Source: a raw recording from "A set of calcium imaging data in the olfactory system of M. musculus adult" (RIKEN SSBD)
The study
Two-photon GCaMP imaging in living mice of sensory neurons, their axon terminals in olfactory bulb glomeruli, and mitral/tufted cells, comparing activity during nasal airflow and during odors at several dilutions.

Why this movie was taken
It is one trial of a concentration series in one mouse, which also has blank and guaiacol-mixture trials. The mouse is tracheotomized, with artificial sniffing (one cycle per 0.6 s, inferred). GCaMP3 is in mitral/tufted cells (dendrites in glomeruli, inferred). Odor: mixture containing acetophenone, 1:100 (inferred from the file label; proportions unknown). Both panels show the same 509 x 24 µm strip, 0.66 µm per pixel. Top: fluorescence in gray. Bottom: dF/F against the mean of 48-53 s; black no change, red +30%, yellow +80%, white +150% or more, blue -25%, cyan -50%. 207 frames, 0.106 s apart, each the mean of 3 scans, cover 48.0-69.8 s of a 73 s recording. Odor onset is not recorded; about 55 s is inferred from sampled trials of the series; the offset is unknown. There is no breathing trace and no motion or bleaching correction, and the narrow strip cuts off most of the field.

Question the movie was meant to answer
Does fluorescence along the strip change around the odor period, and if so where, when, in which direction, and with any sniff rhythm?

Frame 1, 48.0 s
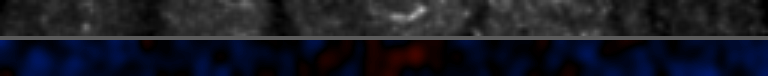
The strip most likely cuts through a row of olfactory bulb glomeruli, where mitral and tufted cells spread their apical dendritic tufts. The tufts form patches of GCaMP3-filled neuropil, separated by dark gaps that are probably periglomerular cell bodies, unlabelled tissue or vessels. In the middle patch a brighter curved process stands out, perhaps a thick dendrite or a tufted cell at the glomerular edge.

Each glomerulus normally collects axons from sensory neurons expressing one odorant receptor. Their glutamate excites the tufts, calcium enters and GCaMP3 brightens, while periglomerular and granule cells provide inhibition. In other work, airflow alone can also drive sensory neurons mechanically, so artificial sniffs may pace these cells before any odor arrives. The trial asks how a concentrated acetophenone-containing mixture changes that ongoing activity: excitation, suppression, or a change in sniff-locked rhythm.

The cells are now in their pre-odor state, about 7 s before the inferred onset. Calcium sits slightly below the baseline mean in most patches, while the middle glomerulus is modestly above it, around its bright process. This could be spontaneous or airflow-driven activity out of step between glomeruli, but noise or slight tissue movement could look the same, and one frame cannot reveal a rhythm.

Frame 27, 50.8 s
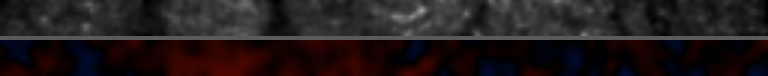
Before any odor, calcium in the mitral and tufted dendrites already pulses with a period of about 0.60 s, matching the artificial sniff. Four glomeruli take part, rising and falling by about 3-6% around their mean. The rhythm is strongest in the tufts left of the middle patch, which crest at about 9% above baseline at 48.95, 49.5 and 50.0 s. The middle glomerulus barely follows, at about 1%. The strip-wide lows near 49.7 and 50.3 s are the troughs of successive sniffs.

The glomeruli hold different phases. The two right-hand glomeruli crest about 0.1 s before the leftmost tufts and those left of the middle, so they are already falling at 49.0 s while the latter are still high.

Because no odor is present, airflow itself is the likely drive. In other work, artificial sniffing or steady airflow activates about half of the imaged sensory axon glomeruli and most of the mitral cell glomeruli, to different degrees (PMC13116878). The nearly silent middle glomerulus probably receives receptors with little mechanical sensitivity, while inhibition may help to shape the falls. Movement is a poor explanation, because the phases and amplitudes follow glomerular borders and the tissue shows almost no lateral shift with the sniff, although axial shift cannot be excluded. Any odor response must exceed these pulses.

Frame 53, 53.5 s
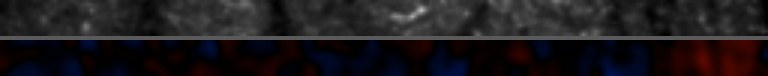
Airflow keeps pacing the mitral and tufted dendrites, one calcium pulse per artificial sniff. The tufts left of the middle patch crest near 51.2, 51.8, 52.4 and 53.0 s, with troughs between, so they are not held up over this interval. Their troughs deepen slightly, to about 8% below baseline at 51.6, 52.1 and 52.7 s, while the far-right tufts reach about 6% above it at 53.5 s.

The fixed phase offset persists. The two right-hand glomeruli still lead by nearly 0.1 s, which is why at 51.7 s they are already rising while the tufts left of the middle are still low. The middle glomerulus stays almost flat.

Each trough probably reflects the pause in sensory drive between inhalations as the GCaMP3 signal decays, and need not be active inhibition. Small axial movement could add to it, but would not easily produce different phases in neighboring glomeruli. The steady phases suggest that each glomerulus converts airflow into its own fixed delay, giving the network a clock against which an odor-evoked shift could be read.

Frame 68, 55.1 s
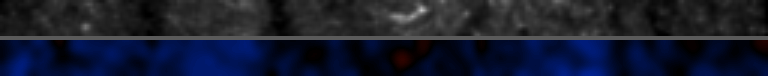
The mitral and tufted dendrites are still cycling with the airflow, with no odor response yet. In the glomerulus left of the middle patch, the tufts crest near 53.7, 54.3 and 54.8 s and reach troughs near 54.0, 54.6 and 55.1 s. These swings of a few percent, one per 0.6 s, continue the rhythm already established, so input remains locked to the sniff.

The two glomeruli furthest right run about 0.1 s ahead. At 54.0 s they have already recovered to baseline or slightly above while the left side is still at its trough, although all four rhythmic glomeruli overlap in the low phase at 54.6 and 55.1 s. The middle glomerulus remains nearly flat. Such stable offsets fit glomerulus-specific airflow responses better than movement of the whole strip.

The trough at 55.1 s, near the inferred odor onset, is about 9% deep left of the middle. It falls at the time expected for an ordinary sniff trough and is not by itself evidence of odor-evoked inhibition. The next airflow-driven rise would be due within about 0.3 s.

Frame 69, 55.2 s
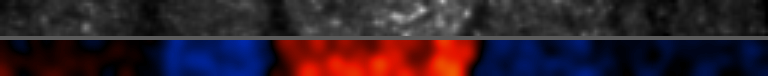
The middle glomerulus has switched on, very probably as the first odor-laden sniff reaches it. Its mitral and tufted tufts go from about baseline to roughly 15-40% above it within one 0.1 s step, far more than its earlier sniff-linked changes of about 1%. The rise fills the dendritic neuropil up to the dark gaps on both sides, across about 135 µm, as expected if sensory axons sharing one receptor release glutamate onto all its tufts together. The spread through the whole tuft also fits known dendritic spiking and glutamate spillover within glomeruli.

Tissue movement is a poor explanation, because the immediate neighbors do not brighten. The glomerulus to the left is about 12% low and those to the right slightly low, while the leftmost tufts return only to about baseline. These lows were already present at 55.1 s, so they probably continue the sniff trough and do not yet show lateral inhibition. The onset falls as the next airflow-driven rise was due, and supports the inferred odor arrival near 55 s.

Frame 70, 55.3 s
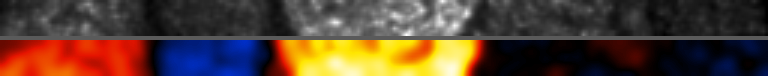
The odor response is spreading to a second glomerulus while the first one builds. In the middle glomerulus, the mitral and tufted tufts climb from roughly 15-40% to about 50-130% above baseline in 0.1 s, so calcium is still entering quickly across the whole tuft. The bright curved process rises less in relative terms, probably because its resting fluorescence is already high.

The leftmost tufts go from near baseline to about 25-45% up, starting roughly one frame later. Their sensory neurons probably carry a different receptor. Lower affinity could delay them, since stronger input often shortens latency, but the same 0.1 s gap appears in the 1:8100 trial, so a fixed difference in when odor or airflow acts on each receptor population is at least as plausible.

The glomerulus between them is about 14% low, although the tissue to the right has returned to baseline. With two active neighbors, inhibition through periglomerular or short-axon cells becomes plausible, but its low began before the response, and an unfinished sniff trough could still explain it.

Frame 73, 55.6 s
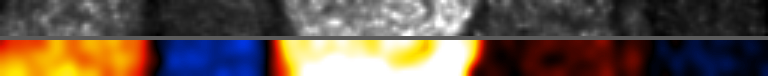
Both odor-driven glomeruli keep accumulating calcium, but more slowly than at onset. In the middle glomerulus, the mitral and tufted tufts rise from about 50-130% to beyond 150% above baseline over nearly half of the patch, where the display limit hides the peak. The leftmost tufts climb from about 25-45% to 45-75%, but pause near 55.5 s, when the first sniff's input probably wanes.

The glomerulus between them stays about 15% low throughout. Before odor, its troughs gave way to a crest within about 0.3 s, and in the blank trial this same cycle rebounds to about 6% above baseline. Here the airflow-driven crest is missing, so the low now looks odor-related.

Its cause stays open. Active neighbors could inhibit it through periglomerular or short-axon cells, or odor could silence its own airflow-driven sensory input. In other work, suppressed calcium in mitral and tufted dendrites nearly always came with reduced glutamate input, which favors the second route (PMC8059884). The tissue right of the middle rises about 7%, within its ordinary sniff range, so strip-wide movement is unlikely.

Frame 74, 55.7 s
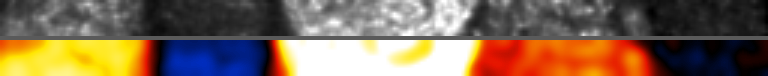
The odor has now recruited a third glomerulus, just right of the middle one. Its mitral and tufted tufts jump from about 7% to roughly 30-55% above baseline in 0.1 s, across about 115 µm and with a sharp edge against the far-right tissue, which stays near or slightly below baseline. The leftmost tufts step up too, to about 65-105%, while the middle glomerulus is mostly beyond the display limit.

This second round of rises comes 0.5 s after the first, close to one 0.6 s sniff cycle, and two glomeruli step up together, so a second odor-laden sniff is the likely drive. The new glomerulus showed only its ordinary airflow-sized rise on the first sniff. Weaker receptor input could need a second sniff to reach threshold, although slow sensory activation or release from early inhibition would also fit.

The glomerulus left of the middle remains about 14% low between active glomeruli, so its odor-related suppression continues.

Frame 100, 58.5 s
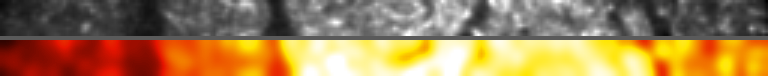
All five glomeruli in the strip are now excited, and the odor response rides on the sniff, one calcium pulse per 0.60 s. Pulses were a few percent around the mean before odor and are now about 10-18% in four glomeruli, while the middle one is clipped near its peak. Within each cycle the leftmost tufts crest first, the middle and right-of-middle ones within about 0.1 s, those left of the middle next, and the far-right tufts last, about 0.23 s after the first. Before odor the right-hand glomeruli led instead, so odor has shifted the phases as well as the amplitudes. Each glomerulus probably combines a fixed airflow delay with odor-specific receptor timing.

Recruitment builds sniff by sniff. The far-right tufts first rise near 56.1 s and then crest at 55-65%. Left of the middle, successive crests climb from 5% to 29, 45, 53 and 61%, so the early suppression is overtaken. The glomerulus right of the middle crests near 130%.

The leftmost crests hold near 98% twice, then sink to 85, 61 and 42%. In other work, higher concentration adapts glutamate input to strongly driven glomeruli and recruits slowly growing input to weakly driven ones (PMC8059884), which fits both trends. Growing inhibition could contribute.

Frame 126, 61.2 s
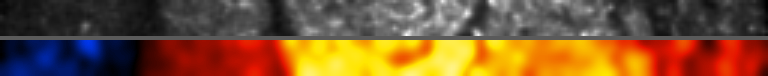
The leftmost glomerulus drops out while the other four keep pulsing with each sniff. Its crests shrink from about 24% at 58.8 s to 12% at 59.4 s, its rhythm disappears by about 60.3 s, and its tufts settle about 8% below baseline. Losing the pulse along with the level suggests that sensory drive itself has failed. Because the baseline already contained airflow-driven activity, a silent input would read below it without any inhibition. In the 1:8100 trial the same glomerulus keeps pulsing to about 70-80% until the odor period ends, so the failure occurs at the high concentration. Receptor adaptation or a conduction block in overdriven sensory axons are likely causes; in anesthetized mice, glomerular habituation has been traced mainly to sensory neurons (PMC4585128). Inhibition remains possible.

The middle glomerulus declines from crests near 134% to 103% by 60.6 s, and the one right of it from 124% to 104%. The tufts left of the middle hold crests of 60-66%. These pulses recur every 0.60 s, so odor-laden sniffs probably continue until about 60.9 s.

At 61.0-61.2 s the next crest is missing left of the middle and feeble right of it. The odor pulses have probably just stopped.

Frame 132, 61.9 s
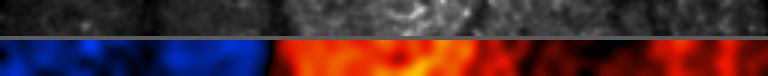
Odor-driven excitation is ending, with each glomerulus letting go differently. The tufts right of the middle glomerulus slide from about 60% above baseline to 10% in 0.6 s. The middle tufts fall from about 80% to 40%, and those left of the middle go from about 20% up, through baseline near 61.6 s, to 15% below. Odor removal at about 61 s is the likely cause, because activity in three more dilute odor trials of this mouse also begins to collapse then. The odor therefore probably lasted close to 6 s.

The falls are nearly smooth, without the usual 0.6 s rebound, so sensory input has dropped sharply and the GCaMP3 signal decays. Even the airflow rhythm is missing left of the middle. That undershoot needs more than passive decay: failed airflow-driven input after strong odor, lingering inhibition or after-inhibition could cause it. The leftmost tufts stay about 10% low and flat.

The far-right tufts keep pulsing, cresting near 41% at 61.5 s and falling to 20% by 61.9 s. This is their ordinary sniff cycle on a lowered plateau, so sniffing itself has not stopped.

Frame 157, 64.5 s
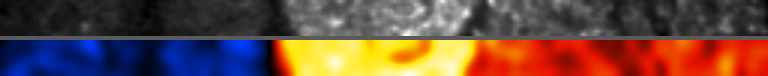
The middle glomerulus fires up again, in time with the sniff. Its mitral and tufted tufts jump from about 40% to 120% above baseline between 62.2 and 62.5 s, then pulse every 0.60 s between about 85 and 123%. Calcium must be entering anew with each breath. Release from inhibition alone would not pulse so strongly, since this glomerulus barely followed airflow before odor. Residual odor in the nose is the likelier drive, perhaps reaching sensory neurons that regain their responses as concentration falls. The three more dilute odor trials show no such second rise: there this glomerulus falls to about 10% by 63.5 s.

The tufts left of the middle stay flat at about 20% below baseline, with almost no sniff rhythm, easing to 15% by 64.5 s. They behave much as they do during dilute odor, when they are suppressed while the middle glomerulus is strongly active, so a low residual concentration would fit. Lateral inhibition or lost airflow input could produce it.

The leftmost tufts remain about 12% low and flat. The glomerulus right of the middle sinks to baseline at 62.3 s and recovers slowly to about 30%, perhaps from adaptation. The far-right tufts pulse between about 20 and 42%, a third of a cycle or more after the middle one.

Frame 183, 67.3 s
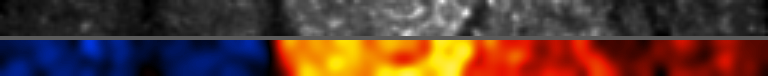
The middle glomerulus is still being driven on every sniff, but each pulse is weaker. Its crests fall steadily from 111% above baseline at 65.0 s to 98, 91, 83 and 68%, with troughs sinking from about 83 to 52%. The persistent 0.60 s pulses show that calcium keeps entering, while the falling crests fit residual odor being cleared or sensory neurons adapting.

The tufts left of the middle regain their sniff rhythm. They had been flat near 20% below baseline, and now pulse between about 17% below and crests that approach baseline, such as 6% below at 65.7 s and 2% below at 66.9 s. Airflow-driven input is probably returning as suppression lifts. Each crest follows that of the middle glomerulus by only about 0.1 s, so the middle glomerulus does not simply inhibit it cycle by cycle. The leftmost tufts stay about 12% low without a detectable rhythm, so their input has not recovered.

The far-right tufts pulse between about 15 and 36%. The glomerulus beside them rises slowly to crests near 40% and its sniff pulse also regrows, now in step with the far right and about 0.25 s after the middle.

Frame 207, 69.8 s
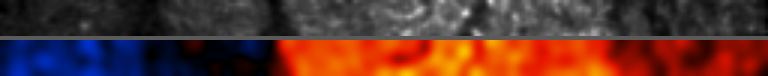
Three glomeruli still pulse with each sniff, out of phase, while the strongest response fades. The middle tufts crest every 0.60 s, at about 69% above baseline at 67.9 s, 61% at 68.6 s and 54% at 69.2 s. The far-right tufts and the glomerulus right of the middle crest about 0.2 s later, a third of a cycle, near 28% and 45% at 68.8 and 69.4 s. The right-of-middle glomerulus is therefore still strengthening slightly as the middle one weakens.

The phase gap is steady across cycles and differs from the pre-odor pattern, so timing as well as level has not reset. Before odor, the far-right and right-of-middle tufts were the earliest. Distinct receptor and airflow delays in each glomerulus could explain this, and uniform movement could not.

The tufts left of the middle have regained a pulse of about pre-odor size, cresting at baseline just after the middle ones, which argues against cycle-by-cycle inhibition by them. The leftmost tufts stay about 10% low but show a faint returning rhythm of about 1%, a quarter of their earlier one. About 9 s after the inferred odor offset, activity still differs from baseline, probably through residual odor in the first three and slow recovery of sensory input in the leftmost.

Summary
Mitral and tufted cells receive sensory axon input in glomeruli, each normally fed by one receptor type, while local interneurons inhibit them. Before odor (48.0-55.1 s), calcium in their tufts pulses every 0.60 s with the artificial sniff, by a few percent in four glomeruli and hardly at all in the middle one. Odor switches on the middle glomerulus at 55.2 s, the leftmost at 55.3 s, the one right of the middle on the next sniff at 55.7 s and the far-right tufts near 56.1 s. The glomerulus left of the middle first stays about 15% low, then climbs sniff by sniff to crests of 60-66%. The leftmost tufts fade from about 56.5 s, lose their rhythm near 60.3 s and stay about 10% low. Excitation collapses from about 61 s, probably at odor offset, but the middle glomerulus restarts at 62.3 s with sniff-locked pulses near 120%. At 69.8 s, three glomeruli remain raised, so the network has not reset.

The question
Yes. Fluorescence changes in space, time and direction: four of the five glomeruli brighten between 55.2 and 56.1 s and the fifth later, far beyond pre-odor swings of under 10% and beyond the blank trial, where brief crests stay below 20% and the middle glomerulus is flat. Decreases also occur: left of the middle early and again after 61.6 s, and in the leftmost tufts late. The early low starts in an ordinary sniff trough, but the next crest is missing here and present in the blank, so it is odor-related. A 0.60 s rhythm is clear before, during and after odor, with a different phase in each glomerulus, and it is absent from glomeruli that have been silenced. Odor lasts about 6 s by inference, since three more dilute odor trials collapse at the same time. Lateral tissue shift is negligible; axial movement was not measured. Percentages are probably underestimates, because the detector offset remains in the baseline. Without a breathing or valve trace, absolute sniff phase stays unknown.

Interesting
1. Two glomeruli reverse sign: left of the middle goes low, high, then low, and the leftmost goes high then low. In the 1:8100 trial the first is only suppressed during odor and the second stays excited, so concentration changes the sign or the persistence. Both also lose their sniff pulse when low, which suggests lost sensory drive as much as inhibition. Image the sensory terminals at both dilutions, and block GABA receptors locally.

2. Odor changes sniff timing as well as strength. Before odor the right-hand glomeruli lead by about 0.1 s; during odor the leftmost leads and the far right comes last, about 0.23 s later. Recruitment order is nearly unchanged at 1:8100, so affinity alone is a poor explanation, and timing may mark odor identity more than concentration. I am confident of the phases, less so of their cause. Repeat with many odors and a logged breathing trace.

3. The middle glomerulus restarts after odor only in the 1:100 trial and not in three more dilute ones. The sniff-locked pulses favor residual odor, perhaps with sensory neurons recovering from overload as concentration falls, over release from inhibition. The restart is clear; its cause is not. Measure odor in the nose, flush it with clean air, and vary sniff rate.

